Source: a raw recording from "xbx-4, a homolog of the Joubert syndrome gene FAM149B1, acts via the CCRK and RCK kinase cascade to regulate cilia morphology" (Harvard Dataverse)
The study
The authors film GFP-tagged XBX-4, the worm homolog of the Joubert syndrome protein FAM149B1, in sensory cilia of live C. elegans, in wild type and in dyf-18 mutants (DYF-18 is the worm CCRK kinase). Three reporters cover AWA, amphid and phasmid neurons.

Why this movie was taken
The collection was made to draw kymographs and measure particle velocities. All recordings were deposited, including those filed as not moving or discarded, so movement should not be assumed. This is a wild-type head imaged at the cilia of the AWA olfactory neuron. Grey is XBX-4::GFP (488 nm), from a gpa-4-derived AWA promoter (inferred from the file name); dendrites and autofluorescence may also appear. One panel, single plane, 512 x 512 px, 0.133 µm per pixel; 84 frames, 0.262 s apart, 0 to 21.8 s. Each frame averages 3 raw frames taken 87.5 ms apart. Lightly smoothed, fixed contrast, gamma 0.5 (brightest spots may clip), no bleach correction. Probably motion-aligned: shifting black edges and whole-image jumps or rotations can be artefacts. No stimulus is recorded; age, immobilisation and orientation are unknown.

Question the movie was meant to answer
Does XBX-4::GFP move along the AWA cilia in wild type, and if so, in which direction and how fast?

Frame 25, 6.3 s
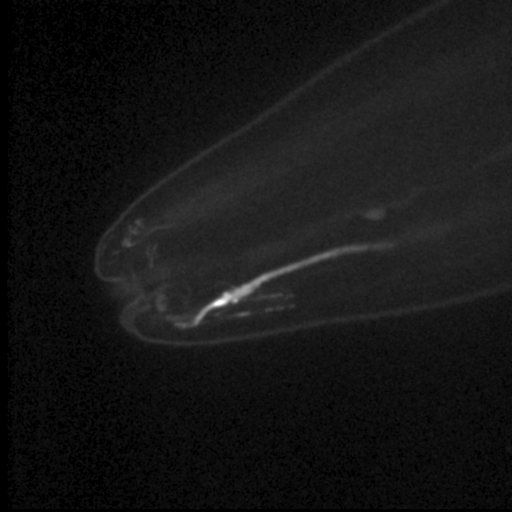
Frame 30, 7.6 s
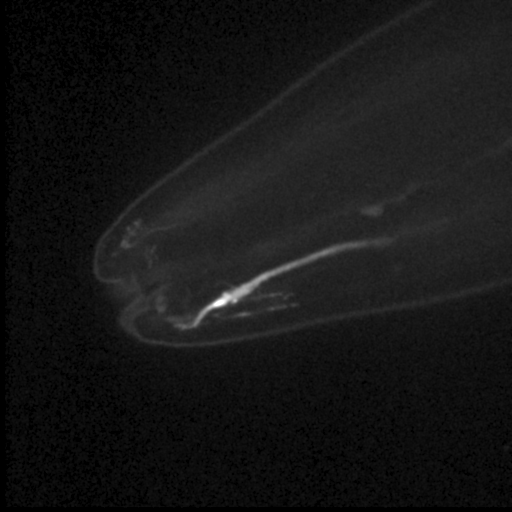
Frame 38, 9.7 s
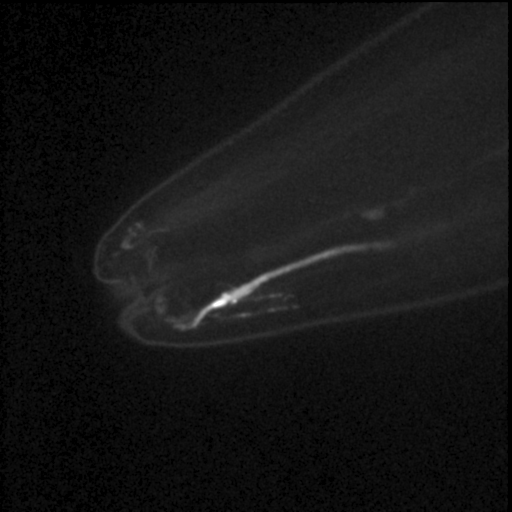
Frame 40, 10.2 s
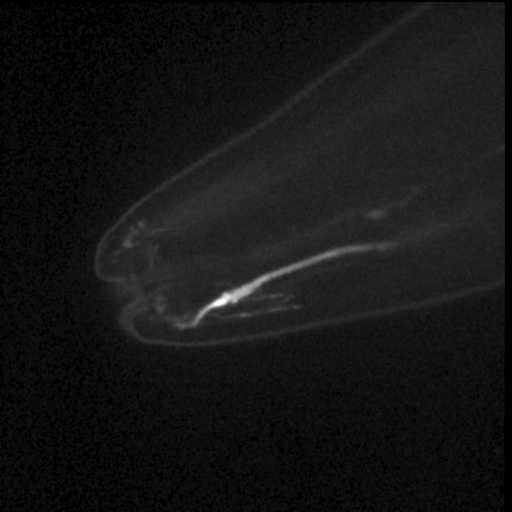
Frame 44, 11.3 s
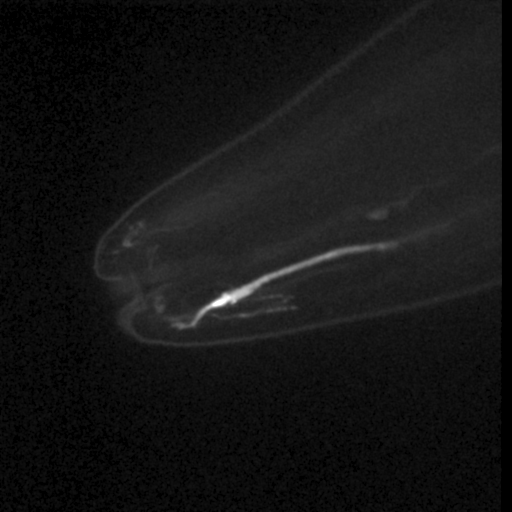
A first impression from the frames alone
Single faint outward-moving XBX-4 band in the stalk. Seen (earlier measurement in the notes): a band about 5% above the standing signal progresses outward about 2.4 µm between about 6.5 and 11 s, roughly 0.6 µm/s, then is lost at the bend. It is too weak to follow by eye in the contact sheets. Known: kinesin-2 IFT in worm cilia runs at about 0.5 to 1.5 µm/s. Inference: XBX-4 may ride anterograde IFT in AWA over a large static pool. It is the only candidate answer in this movie to the study's question. The head tilts in the same seconds, so a sweep of focus along the sloping stalk is a serious rival.

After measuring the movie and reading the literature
A protein band seems to move outward
In one smell-sensing cilium of a living worm, a faint brighter patch of the protein XBX-4 appears once to move nearly 2 micrometres from base towards tip at about half a micrometre per second, but the head tilts in the same seconds, so a change of focus is not fully excluded.

The AWA cilium has a stalk a few micrometres long, filled so brightly with XBX-4::GFP that moving material must be seen against a standing pool. The first reader reported one faint outward band there and suspected focus.

A crest is there, once, in 1 of 4 wild-type movies. After realignment it runs from in front of the clipped base peak towards the tip between frames 26 and 41, at about 0.45-0.55 µm/s over 1.7 µm, fading from 12-13% to 5%. Speed, distance and end point differ from the first report. A weaker second crest may follow. It exceeds inward lines more than twofold, but shuffled controls only marginally (gain-only p = 0.053).

First, what speaks against transport. No IFT marker or focus stack exists, so mechanism is untested. The head tilts in the same seconds, the stalk brightens by about 20% and stays bright, and it narrows by 3-5%. Removing four pose signals erases the crest (p = 0.75). Corrections of this size also remove much of an artificial band, so this is a failed test, not a refutation. A slow one-way focus drift remains possible.

What speaks for it: the tilt reverses at frame 32 but the crest continues outward. Frames of matched tilt before and after the reversal differ in all 5 pairs, by 0.15-0.22 against noise of 0.04, and the crest survives a two-signal tilt correction (p = 0.007). The dendrite shows no diagonal. In 2 of 2 dyf-18 movies, probably one animal, the same stalk shows repeated outward bands at 0.50 and 0.60 µm/s, so the method sees such movement and XBX-4 can move this way in that mutant.

The 3 other wild-type movies show nothing convincing, but a single 10% band would rarely have been found there (0-10 of 20). Wild-type repetition is therefore not shown, and its absence means little.

Processing: each frame averages three raw frames, which blurs movement by about 0.13 µm at this speed and could not make a travelling crest; nor could smoothing or gamma. Single-plane imaging could, through focus; normalisation may exaggerate the second crest (inference).

I put outward transport at about 65%, focus at 28%. It is not new: the deposit's description names XBX-4::GFP movement in AWA, with velocities. The paper could not be opened. The nearest opened paper, PMC11593760, films OSM-6 in the same stalk. Whether bands are rarer in wild type than in dyf-18 is open.

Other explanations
1) Focus change along the sloping stalk: about 28%. For: same seconds; lasting brightness rise of about 20%; 3-5% narrowing; erased by four pose signals. A slow one-way focus drift would escape the matched-tilt test. Against: matched-tilt pairs differ (5 of 5); the earlier opposite tilt (frames 12-20) gives no outward diagonal; no diagonal in the dendrite.
2) Chance alignment of correlated noise: about 5%. p = 0.053 by gain-only line test, 0.007 after tilt removal.
3) Registration slip: about 2%. Local shifts are below 1 px, the band travels about 13 px (inference).
4) Membrane or diffusive wave rather than motor transport: not separable here; it lies inside the 65%.

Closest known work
Nearest opened paper: PMC11593760 (passages read). OSM-6 is filmed moving in the wild-type AWA primary stalk, rarely in the branches; this stops within 1.5 h at 30 C in kap-1; osm-3(ts). Same: cilium and stalk. Differs: OSM-6, not XBX-4.
Source: PMC8692433 (not openable; record read): same protein, neuron, genotypes and measurement.
PMC13126320 and PMC9391949 (passages read): cite xbx-4 for cilium shape and kinase order; nothing on XBX-4 movement in the passages read.
PMC11043347 (listing only): cargo joins anterograde IFT trains in C. elegans chemosensory cilia.
Left as new: nothing established; only the open wild-type versus dyf-18 band rate.

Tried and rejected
- Base peak as reference: clipped.
- Four- and ten-term pose corrections erase the track: reported as adverse, not decisive, because they also remove much of an injected band.
- Frames 2-24: 0.292 at 0.55 µm/s, null 0.276, inward 0.243: no second event claimed.
- Frames 63-84: abrupt image change at 62-63; outward 0.129 against null 0.218, inward 0.237: no outward movement.
- AWA-wt_082: alignment jump near frame 108; first 105 frames used.
- Other wild-type 'best' outward values exceed their nulls only slightly (for example 0.113 against 0.086), mostly at 1.0-1.5 µm/s with similar inward values; not counted as movement.
- Single-band injection into the dyf-18 movies (1-2 of 20) is uninformative, because real bands there already exceed 10%.

